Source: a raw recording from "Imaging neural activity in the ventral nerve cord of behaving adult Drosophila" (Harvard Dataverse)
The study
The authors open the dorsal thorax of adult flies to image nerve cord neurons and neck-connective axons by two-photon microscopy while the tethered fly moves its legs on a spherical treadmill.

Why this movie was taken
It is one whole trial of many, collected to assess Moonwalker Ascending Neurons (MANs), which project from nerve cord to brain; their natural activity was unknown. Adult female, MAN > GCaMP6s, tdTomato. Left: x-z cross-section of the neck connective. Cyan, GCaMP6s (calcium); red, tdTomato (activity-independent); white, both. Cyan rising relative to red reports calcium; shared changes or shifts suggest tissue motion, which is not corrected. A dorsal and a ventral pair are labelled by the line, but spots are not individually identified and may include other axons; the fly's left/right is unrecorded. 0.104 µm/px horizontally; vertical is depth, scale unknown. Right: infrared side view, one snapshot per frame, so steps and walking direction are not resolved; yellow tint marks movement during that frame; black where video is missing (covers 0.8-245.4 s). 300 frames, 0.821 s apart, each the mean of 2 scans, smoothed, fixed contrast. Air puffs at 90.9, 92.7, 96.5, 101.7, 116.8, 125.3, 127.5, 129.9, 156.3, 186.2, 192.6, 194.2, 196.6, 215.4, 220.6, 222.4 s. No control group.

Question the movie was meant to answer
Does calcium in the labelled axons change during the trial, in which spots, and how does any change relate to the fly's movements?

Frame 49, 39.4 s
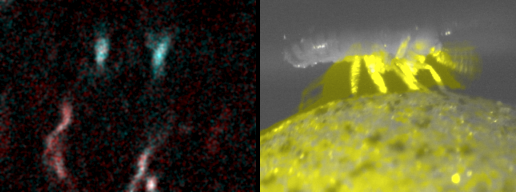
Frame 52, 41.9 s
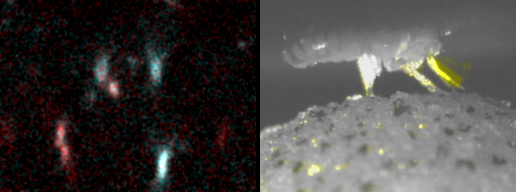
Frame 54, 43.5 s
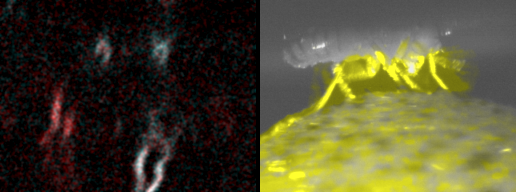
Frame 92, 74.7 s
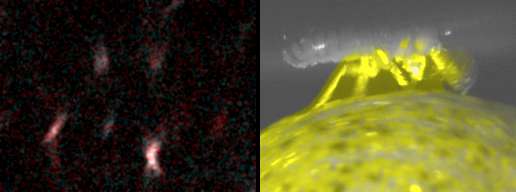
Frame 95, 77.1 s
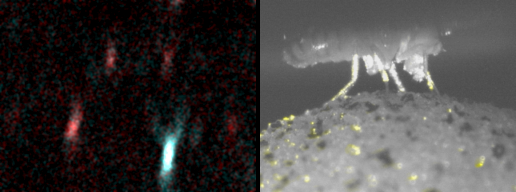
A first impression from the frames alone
A deep axon usually becomes active one to several seconds before the pair fires. The notes treat the pair and deep axons as separately driven, but their times suggest an order. Deep calcium is raised at 36.9 s before the pair at 38.6 s, at 51.7 before 54.2, at 62.4-64 before 66.5, at 130.5-132.2 before 133, at 169 (A climbing) before 171.5, and at 235.6-238.0 before the small pair rise at 238.9 s. The leading axon may be A or B. The 199 s burst is an exception, since A reaches balance only at 201 s. Deep activity also occurs without a pair burst (77, 126, 157-161, 177-181, 212 s), so it would be permissive at most. Inference: an asymmetric leg event or posture change, signalled by deep axons, may come just before the action that recruits the pair. Deep activity is common, so chance order is a real alternative.

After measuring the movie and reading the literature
Deep fibres often precede the pair, without specificity
In a fly's neck, deeper nerve fibres often light up before a shallower pair, but in the recorded trials this happens no more often than expected from how busy the deep fibres are and, in one fly, from when each signal arises in a bout of walking.

Against my own reading first: I expected one account, timing within walking bouts, to explain the order everywhere. It does so only in fly2. In the main movie just 1 of 9 pair rises falls in the delay window that holds 20 of 22 in fly2, and deep axon A is more active before pair rises than at matched frames (0.55 against 0.24). Causal tests cannot be run here.

The moonwalker line labels two pairs of ascending neurons. The first reader saw a deep axon become active before most bursts of the shallow pair and suggested that a leg event signalled by the deep axons precedes the action that recruits the pair. The ratio changes are real and nearly independent of red brightness. Most listed times hold, but two pair rises were omitted.

The order is not specific. The higher deep axon is elevated in 75% of frames. In the main movie 6 of 9 pair rises follow a deep rise within six frames, against 57% expected at frames matched for time in the bout (p = 0.41); 4 of 9 have one after. With nine events, a modest effect would be missed.

In fly2 the order is common (7 of 12, 8 of 10) and, in one trial, beyond circular shifts, so the measure can detect order. But a deep rise falls near movement onset in 18 of 25 bouts and the pair rises about 4 s later. Matched frames give the same lead (0.57 and 0.80), and swapping deep traces between bouts leaves it (p = 0.83, 0.61). In fly3, which rarely stops, 3 of 8 lead and 4 of 8 trail.

The activities also separate: fly2 walks 22 s with high deep activity and no burst; A stays high in a motionless fly while the pair is silent. So A is not simply a walking signal.

What remains is a level effect: A in the main movie, 6 of 9 events; fly3 7 of 8, but 2 of 3 with local matching; fly2 only against local frames unmatched for bout time. B shows none. I leave 17% for a deep state favouring bursts.

Averaging two scans per 0.82 s frame could produce one-frame leads, not fly2's delay. Clipped green flattens peaks; a less clipped measure agrees.

The source paper ties dorsal MAN events to six-leg push-down; a later survey finds MANs encode pushing and, weakly, forward walking. Neither, in passages read, times deep against shallow axons. Scope: three flies, four trials; axon identity, push-down and mechanism are inferred or untested.

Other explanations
1. A deep axon state or event raises the chance of a pair burst: about 20%. Seen for: A's level result (6 of 9 events), fly3 level result before local matching, fly2 local-level result. Against: rise order not above matched frames in any of 4 trials, B shows nothing, bout swapping leaves the lead, 3 of 9 main rises have low A before them (0.24, 0.09, 0.11). With 9 main events a modest effect would be missed.
2. Pure chance alone everywhere: about 10%. Adequate for main counts (p = 0.19) and fly3, not for fly2 1823 against circular shifts.
3. Motion, display or indicator artefact: about 5%. Ratio nearly independent of red; spots change colour separately. Green clips on the brightest pixels in some frames (up to 0.93 of the pair's and all of the deep axons' brightest 120 px, main), which flattens peaks; the 500 px measure clips less and gives the same conclusions. Averaging 2 scans and 0.82 s frames blurs onsets by about a frame, so 1-frame leads here could be produced by it, not the 3-4 s delays in fly2. Different baselines could bias rise times.

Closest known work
PMC6197219 (opened): nearest; same flies and line, dMAN events with six-leg push-down. Differs: nothing read on ventral axons or order between pairs.
PMC10076225 (opened, passages): survey including MANs; most ANs encode self-motion; MANs show pushing and backward walking, more weakly forward walking, which often co-occurs with pushing. Same: MAN signals tied to movement states. Differs: no dorsal-ventral timing in the passages read.
PMC10168698 (not opened, abstract only): brain-wide activity tied to walk bouts.
Left as new: only the descriptive fly2 delay (20 of 22 pair rises, one fly) and A's level before bursts (6 of 9 events), both unreplicated.

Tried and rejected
'Deep elevated before': deep is elevated 75% of the time. Cross-correlation asymmetry: not significant. Derivative cross-correlations: r 0.12-0.28, inconsistent lags. Circular shift alone: breaks bout structure, so matched frames and bout swapping were used. Level against frames within 20 s: positive in fly2, but those frames are not matched for time in bout. Faint green second deep spot in fly2: raw green higher before pair rises (p = 0.003, 0.021), against my reading, but red 0.04 gives no usable motion reference. Could not be run: push-downs scored separately (near-binary movement measure, snapshots), faster onsets, further trials of fly5, walk-onset test in fly3 (0 onsets), any causal test.

